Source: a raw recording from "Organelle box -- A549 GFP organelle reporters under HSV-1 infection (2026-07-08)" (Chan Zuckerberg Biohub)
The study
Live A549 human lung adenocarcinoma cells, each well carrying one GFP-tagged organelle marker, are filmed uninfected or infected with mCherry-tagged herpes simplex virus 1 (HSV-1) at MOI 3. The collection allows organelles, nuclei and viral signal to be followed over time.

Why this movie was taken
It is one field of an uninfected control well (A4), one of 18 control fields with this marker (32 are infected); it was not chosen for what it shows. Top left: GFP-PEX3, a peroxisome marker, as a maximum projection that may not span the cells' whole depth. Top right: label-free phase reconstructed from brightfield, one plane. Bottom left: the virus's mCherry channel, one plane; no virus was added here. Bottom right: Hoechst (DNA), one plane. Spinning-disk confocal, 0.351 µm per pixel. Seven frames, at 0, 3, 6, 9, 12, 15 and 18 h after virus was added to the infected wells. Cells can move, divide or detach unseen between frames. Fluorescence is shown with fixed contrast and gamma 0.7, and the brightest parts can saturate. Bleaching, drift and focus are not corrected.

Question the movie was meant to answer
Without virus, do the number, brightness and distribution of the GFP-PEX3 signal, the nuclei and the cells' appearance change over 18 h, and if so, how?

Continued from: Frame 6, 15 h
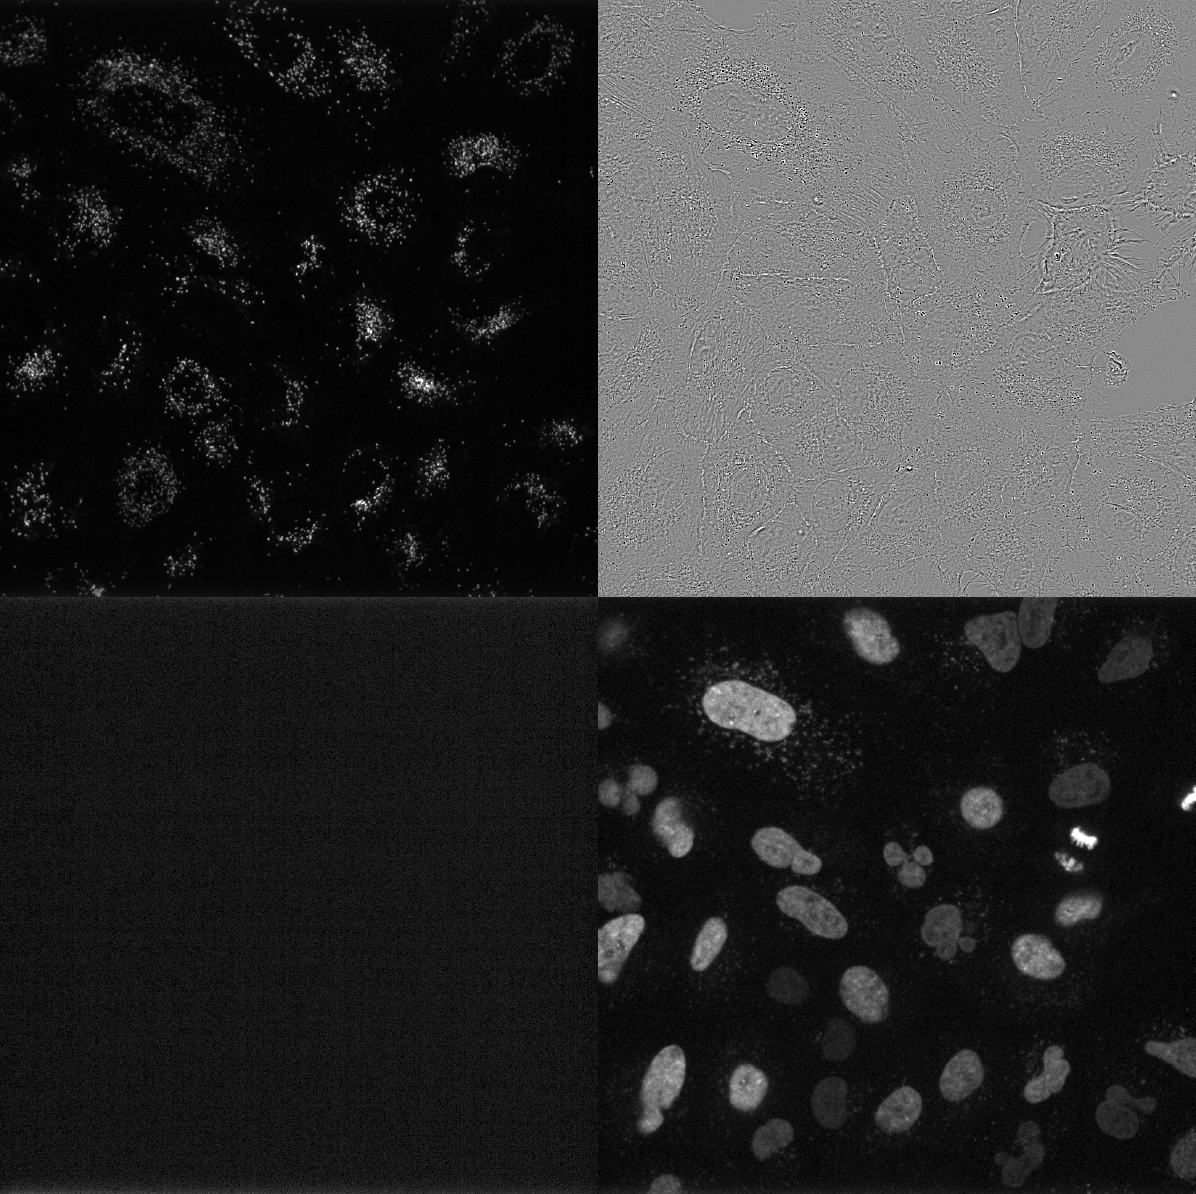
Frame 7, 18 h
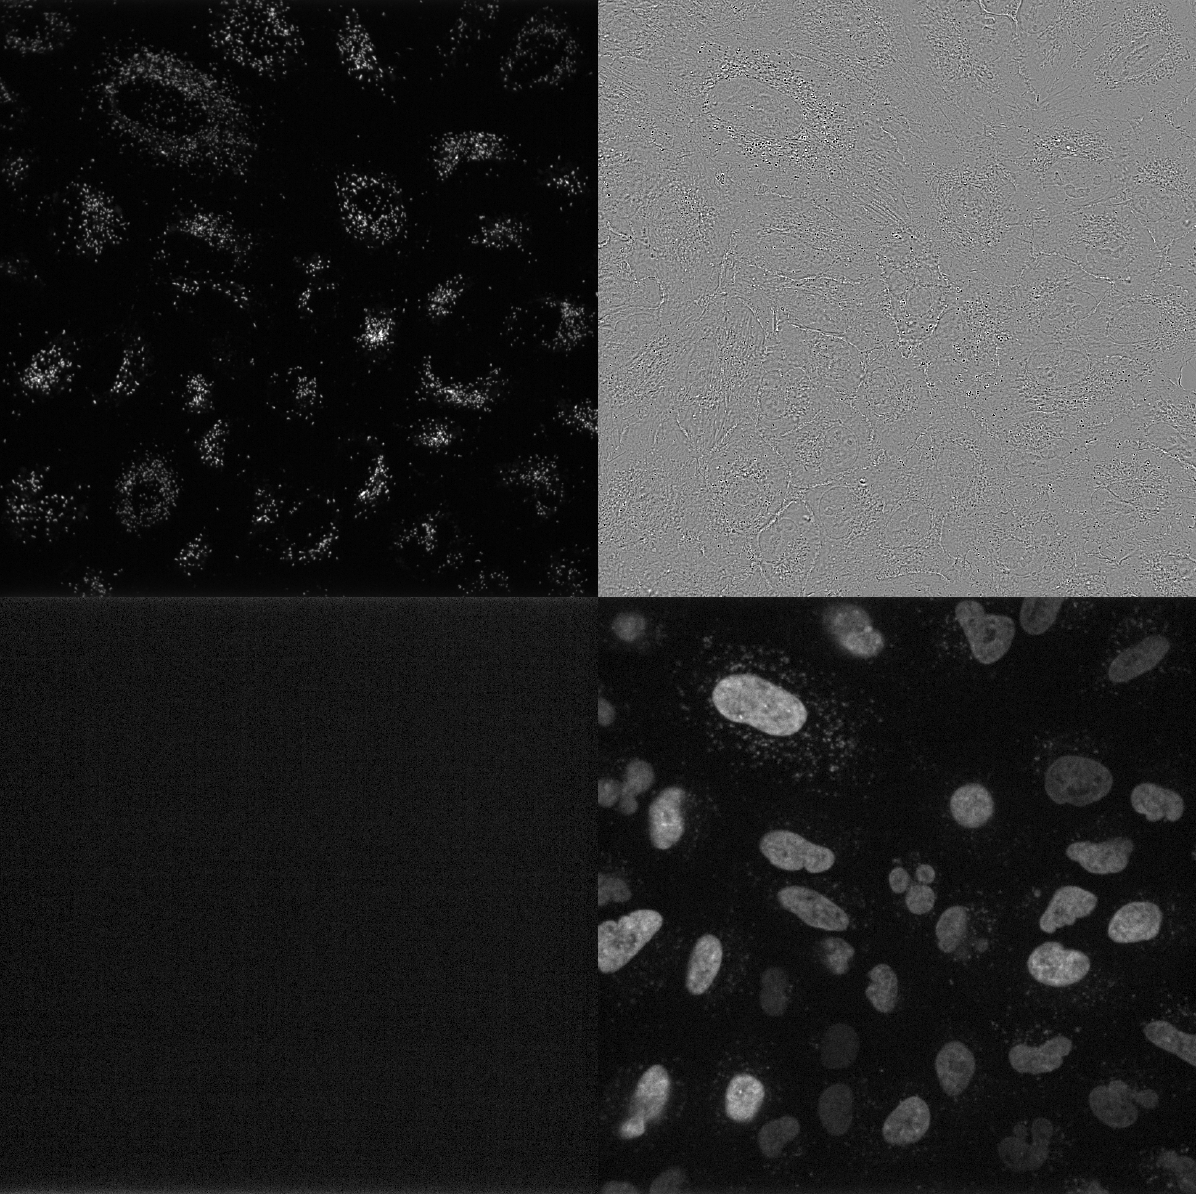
The A549 population has closed the sheet, and no cell is caught in mitosis in this frame. The chromosome masses beside the right-hand gap are gone; several lobed interphase nuclei, each with GFP-PEX3 puncta nearby, now occupy spread cells there. Division probably supplied some of these cells, though movement makes parentage uncertain. In the central cluster, one oval nucleus has been replaced by two smaller, irregular ones, probably another division completed between frames; puncta are clear beside only one, suggesting uneven partition or hidden peroxisomes.

Just beside them, the dim-nucleus daughters have drawn their peroxisomes into tight juxtanuclear clusters, while a neighbour near the closed gap has opened its compact cluster into an arc, so individual cells redistribute peroxisomes in opposite directions.

Over 18 h, nuclei rose from about thirty to about forty, partly perhaps by immigration. Without virus, detected GFP-PEX3 puncta per nucleus stayed near 40-45 from 3 h onward, but each punctum became about a fifth dimmer, and GFP signal per nucleus ended roughly a tenth below its 3 h value. Dilution of the reporter through division, bleaching or gradual focus change could each cause this mild fading. mCherry remained background.

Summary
A549 cells maintain peroxisomes by growth, division and pexophagy, position them along microtubules and share them between daughters at mitosis. GFP-PEX3 reports the peroxisomal membranes. At 0 h the frame was out of focus, so dim puncta near nuclei in a gapped sheet give no brightness baseline. By 3 h puncta and nuclei were sharp. One bright nucleus condensed and had dwindled against its neighbour by 9 h, consistent with death and engulfment; that neighbour was in anaphase at 15 h.

Cells kept dividing throughout. One probable faulty division had left two many-piece cells by 3 h, when another cell was in anaphase with a chromatin bridge. Two probable divisions finished by 6 h, and the nuclei broadened by 9 h. At 12 h one cell showed condensed chromosomes, another was probably in prophase and two new nuclear pairs had appeared; at 15 h two more cells were mitotic, one in anaphase. Peroxisome clusters became sparse rings or arcs in mitotic cells, and puncta accompanied most probable daughters. Individual interphase cells meanwhile compacted or opened their clusters. Division, migration and spreading closed the gaps by 18 h, when nuclei had risen from about thirty to about forty.

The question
The movie answers it partly. Without virus, total GFP-PEX3 signal rose by about a quarter from 3 to 18 h as cells multiplied. Detected puncta per nucleus stayed near 40-45, while each punctum dimmed by about a fifth and GFP per nucleus ended about a tenth lower. Three other uninfected fields also ended with dimmer puncta and less GFP per nucleus, so this mild fading is a control trend, from reporter dilution, bleaching or focus. Peroxisomes remained mostly perinuclear and were rearranged cell by cell, with no sheet-wide shift. Nuclei multiplied through mitosis, seen directly at 3, 12 and 15 h, and cells closed the sheet by 18 h. One probable death appeared early, and mCherry stayed at background. Overlapping puncta, saturation, cells cut by the field edge and possibly incomplete depth limit these counts.

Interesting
1. Cells with multi-piece nuclei survive: one at the left edge persists from 0 to 18 h without visible division or death. The two central ones were probably born by 3 h from one faulty division; by 9 h one had gathered its pieces into a lobed nucleus, while the other kept three pieces to 18 h. Persistence is fairly certain. Arrest is a guess, because 15-18 h may be shorter than one cell cycle. Longer tracking with a FUCCI cell-cycle reporter, then p21 and lamin B1 staining, would test it.

2. The cell with the largest nucleus (about 500-550 µm²) never visibly divides and keeps an extensive peroxisome ring, while the detectable Hoechst dots around it rise from about 100 at 3 h to about 170 at 18 h. It may be polyploid, with peroxisomes and mitochondrial DNA scaled to its size, or its lysosomes may accumulate dye. I am confident of the pattern but not of the cause. Measuring DNA content, full-depth peroxisome counts, and TFAM and LAMP1 co-labelling would distinguish these.

3. Hoechst brightness differs persistently between neighbours, and one very dim nucleus probably divided between 12 and 15 h into two dim ones. This could reflect inherited dye efflux; A549 cultures elsewhere contain a Hoechst-excluding side population with raised ABCG2 (PMC5354815). DNA content or focal depth could contribute, so confidence is low to moderate. An ABCG2 inhibitor with fixed-cell DNA staining and z-stacks would test it.

